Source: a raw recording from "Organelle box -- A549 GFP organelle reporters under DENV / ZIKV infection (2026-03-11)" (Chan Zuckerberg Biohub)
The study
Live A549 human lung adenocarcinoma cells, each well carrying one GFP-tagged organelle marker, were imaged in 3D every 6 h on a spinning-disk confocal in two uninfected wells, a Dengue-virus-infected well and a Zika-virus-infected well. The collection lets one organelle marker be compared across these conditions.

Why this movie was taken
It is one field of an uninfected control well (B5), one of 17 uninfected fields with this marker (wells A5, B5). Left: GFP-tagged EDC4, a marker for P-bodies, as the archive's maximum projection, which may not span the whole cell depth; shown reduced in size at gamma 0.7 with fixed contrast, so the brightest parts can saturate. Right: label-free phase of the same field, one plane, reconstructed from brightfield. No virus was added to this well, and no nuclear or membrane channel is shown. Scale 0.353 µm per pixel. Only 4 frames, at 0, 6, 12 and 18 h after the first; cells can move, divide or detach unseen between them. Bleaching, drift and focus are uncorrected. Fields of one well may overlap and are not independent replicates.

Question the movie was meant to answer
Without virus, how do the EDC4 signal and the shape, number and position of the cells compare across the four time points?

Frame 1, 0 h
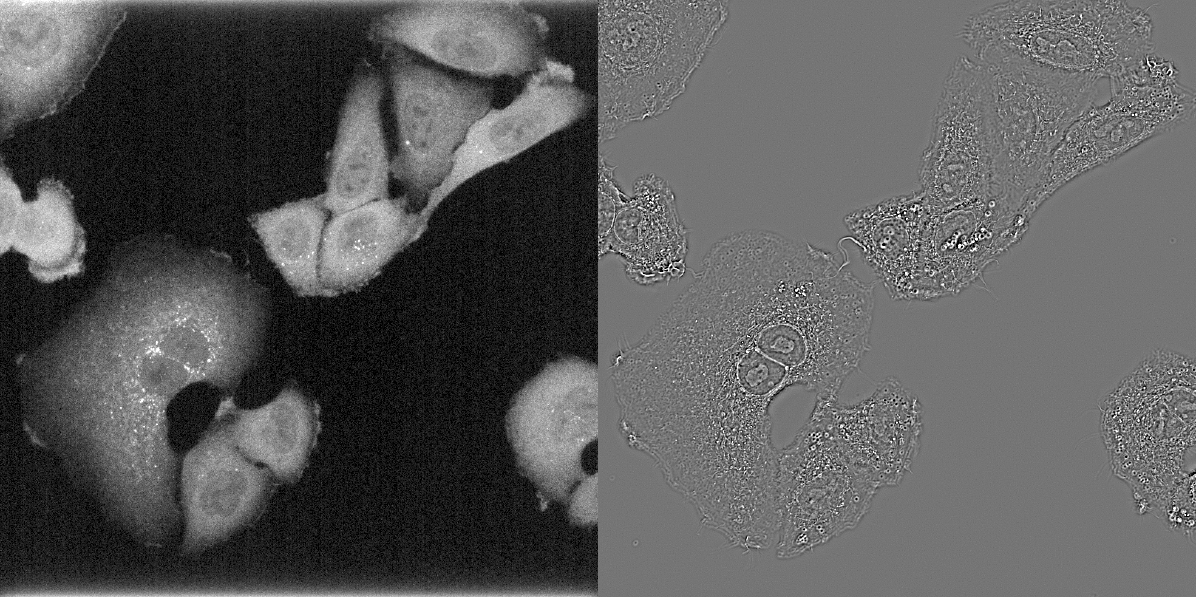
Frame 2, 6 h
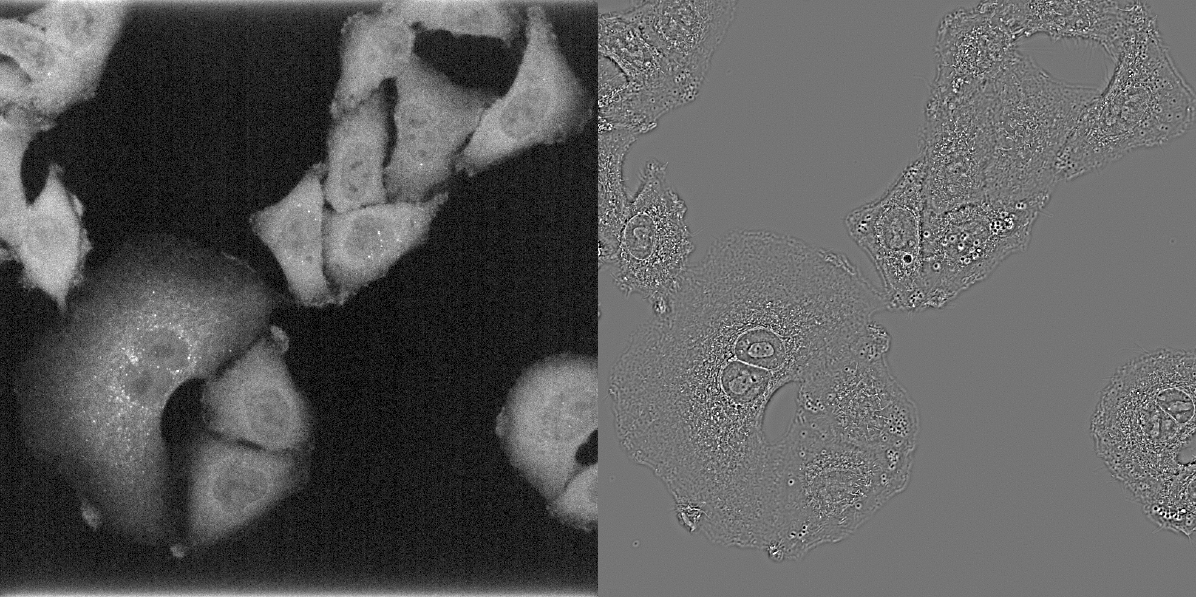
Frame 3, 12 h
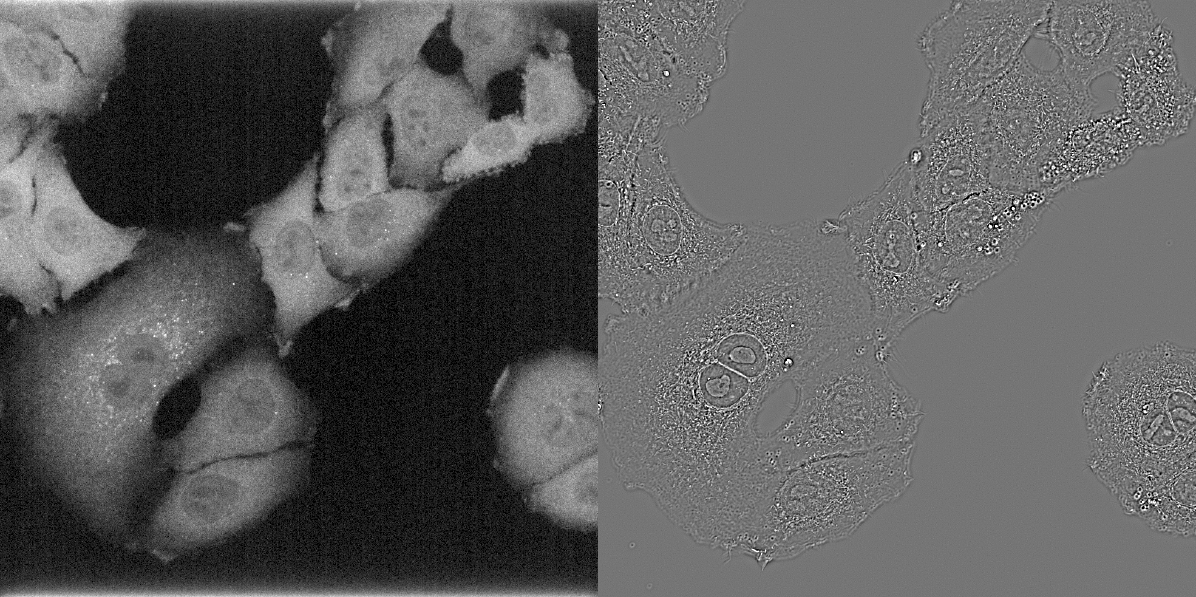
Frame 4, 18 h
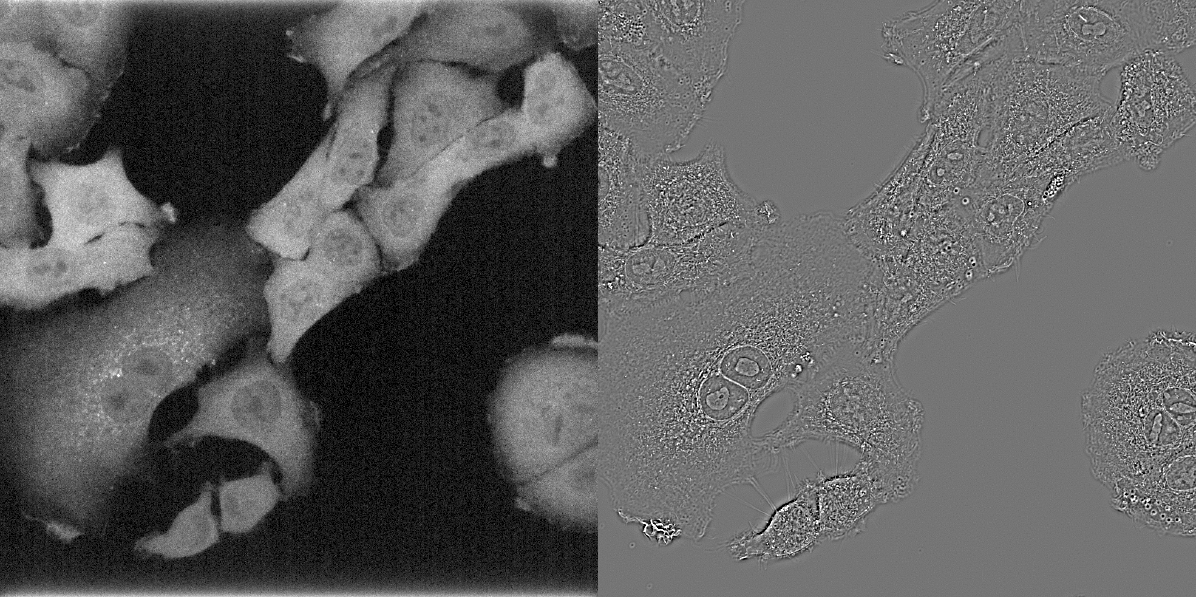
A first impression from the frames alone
The giant alone holds a dense perinuclear cloud of EDC4 puncta, and the cloud thins while its phase granules stay. Frames: many small EDC4-GFP puncta ring both nuclei at 0 h and become sparser and weaker to 18 h, while the cytoplasm around them dims little. The coarse phase granules around the same nuclei look similarly abundant at all four times. Knowledge: P-bodies are small condensates expected to give little phase contrast, whereas lysosomes and lipid droplets are often visible in phase and can autofluoresce. Inference: GFP puncta and phase granules may be two populations, and the persistence of one while the other fades would favour condensates dissolving or GFP-loaded compartments being cleared. Focus change and selective bleaching remain possible.

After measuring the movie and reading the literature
P-body marker specks fade in a giant cell
In one giant uninfected lung cancer cell, bright specks of a P-body marker around its two nuclei became fewer and dimmer over 18 hours, but specks were not confined to that cell, a similar decline occurred in the other fields examined, and the images cannot tell whether all the specks are true P-bodies.

EDC4 is a scaffold of P-bodies, cytoplasmic mRNA condensates. The first reader saw EDC4 puncta around the nuclei of a giant uninfected cell fade over 18 h while phase granules stayed, and inferred two populations. The decisive tests (untagged cell, LAMP1 or DDX6 stain, z-stack) cannot be run on these files, so identity and cause stay untested.

The fade is real in this one cell. Amplitude of its brightest spots fell 39% while cytoplasm fell 8%, and absolute counts fell 75 to 42 (p=0.003). After normalising contrast to local intensity, counts were 48, 38, 38, 31, only suggestive (p=0.071). The course is not monotonic. Spot width did not grow and phase granules stayed, with a dip at 6 h.

'Alone' does not hold. This is the densest cell of its field, but a small neighbour has puncta, and two large binucleate cells elsewhere have weaker perinuclear clouds. Puncta excess per cell area was also lower at 18 h than at 0 h in 5 of 5 other movies, though barely in one Zika field. One of the other giants lost some peaks while the rest brightened, so no single cause covers all cells.

Are the puncta separate from the phase granules? In the giant, GFP and phase texture correlate at all four times (r 0.16-0.28) and not with phase of other times; 36-49% of puncta are on bright phase pixels v 12-13% by area. I first took this to mean that puncta are granules. A further test went against that: away from puncta the correlation is nearly as strong (0.14-0.24), and dark GFP spots sit on dark phase. Dense cytoplasm, organelles excluding GFP, or less likely leakage could produce it. The contrasting bright cells of the Zika field are null at 0 and 6 h but weakly positive later. So spatial independence is contradicted, while two populations remain possible.

Could image processing produce it? The GFP is a maximum projection that may miss part of the cell, reduced in size, and phase is one plane. A slab shift could lower puncta without widening them, projection can create or hide overlaps, and bleaching selective for puncta would mimic loss. Uniform bleaching alone fits poorly.

The likeliest reading, inferred, is a decline shared across the experiment. The nearest paper, PMC8547432, found fewer EDC4 puncta at higher density in fixed endothelial cells; here density, time and light exposure are confounded. What is left as new is one descriptive live case. The record says nothing of it. Low interest: a caution that puncta in this channel should not be counted as P-bodies without an untagged control.

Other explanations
1. Condensates dissolving while a separate granule population stays (first reader): amplitude falls far more than cytoplasm, granules stay, and 51-64% of puncta are not on bright phase. Against: textures are correlated at 4 of 4 times; normalised count loss is p=0.071. Neither excluded nor shown; real P-body loss in this cell about 35%.
2. P-body decline with cell density: fewer EDC4 puncta at higher density in HUVEC (PMC8547432). Density and time are confounded here, and ZIKV_8 cell cover rises only 0.31 to 0.39. This is one way for rival 1 to happen.
3. Selective bleaching or fading of autofluorescence: predicts amplitude loss in all cells. Against: U1_2 giant peaks brighten. About 30%.
4. Focus or projection-slab shift: spot width steady, but a slab shift would not change width. About 20%.
5. Lysosome-like granules as the puncta: 36-49% phase-bright. Against: match not puncta-specific.
6. Dense cytoplasm, organelle exclusion of GFP, or channel leakage giving the phase match: supported by r away from puncta 0.14-0.24. Leakage is less likely, as nuclear r is -0.06 to -0.23, but not excluded.
7. Uniform bleaching or saturation as sole cause: poor fit (relative amplitude falls; saturated at most 0.09%).

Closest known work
Nearest: PMC8547432 (passages opened). Same: EDC4 puncta per cell are more numerous at low density. Different: fixed HUVEC, separate wells, no phase image, no giant cell. Left as new: only a live descriptive case in one A549 giant.
PMC3534667 (passages opened). Same: live P-body counts, GFP-Dcp1a with DIC. Different: U2OS, numbers follow S phase and mitosis; no granule overlap in the passages read.
PMC9445497 (passages opened). Same: autofluorescence, including lysosomal compartments, limits GFP tags. Different: mainly C. elegans, not EDC4.
PMC12669041 (abstract only): quantitative phase measures reconstituted condensates, so condensates need not be phase-invisible; in vitro.

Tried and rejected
My first reading, that the phase match identifies puncta as dense granules, was withdrawn: correlation is nearly equal away from puncta.
The contrast case was weaker than first stated. Bright ZIKV_8 cells: z=-0.2, -0.3 at 0, 6 h but 2.4, 2.0 at 12, 18 h (29/94 phase-bright at 18 h); only the >0.15 subset stays null at all times. The rest of that field is positive (z=6.9-8.9). The small neighbour (n=21, 14; CI up to 0.33, 0.61 sd) is low-powered. Non-giant cells of the main field are positive too (z=2.0-3.9).
'Only the giant has puncta' rejected.
Ring bounds: decline and correlation hold for three rings.
Contrast>0.2 outside the giant lies at or below the dark-spot null in most fields, so it cannot rank weak cells. The dark-spot null itself includes nucleoli and gaps between cells.
Absolute thresholds favour a decline when intensity falls; p-values treat puncta as independent.

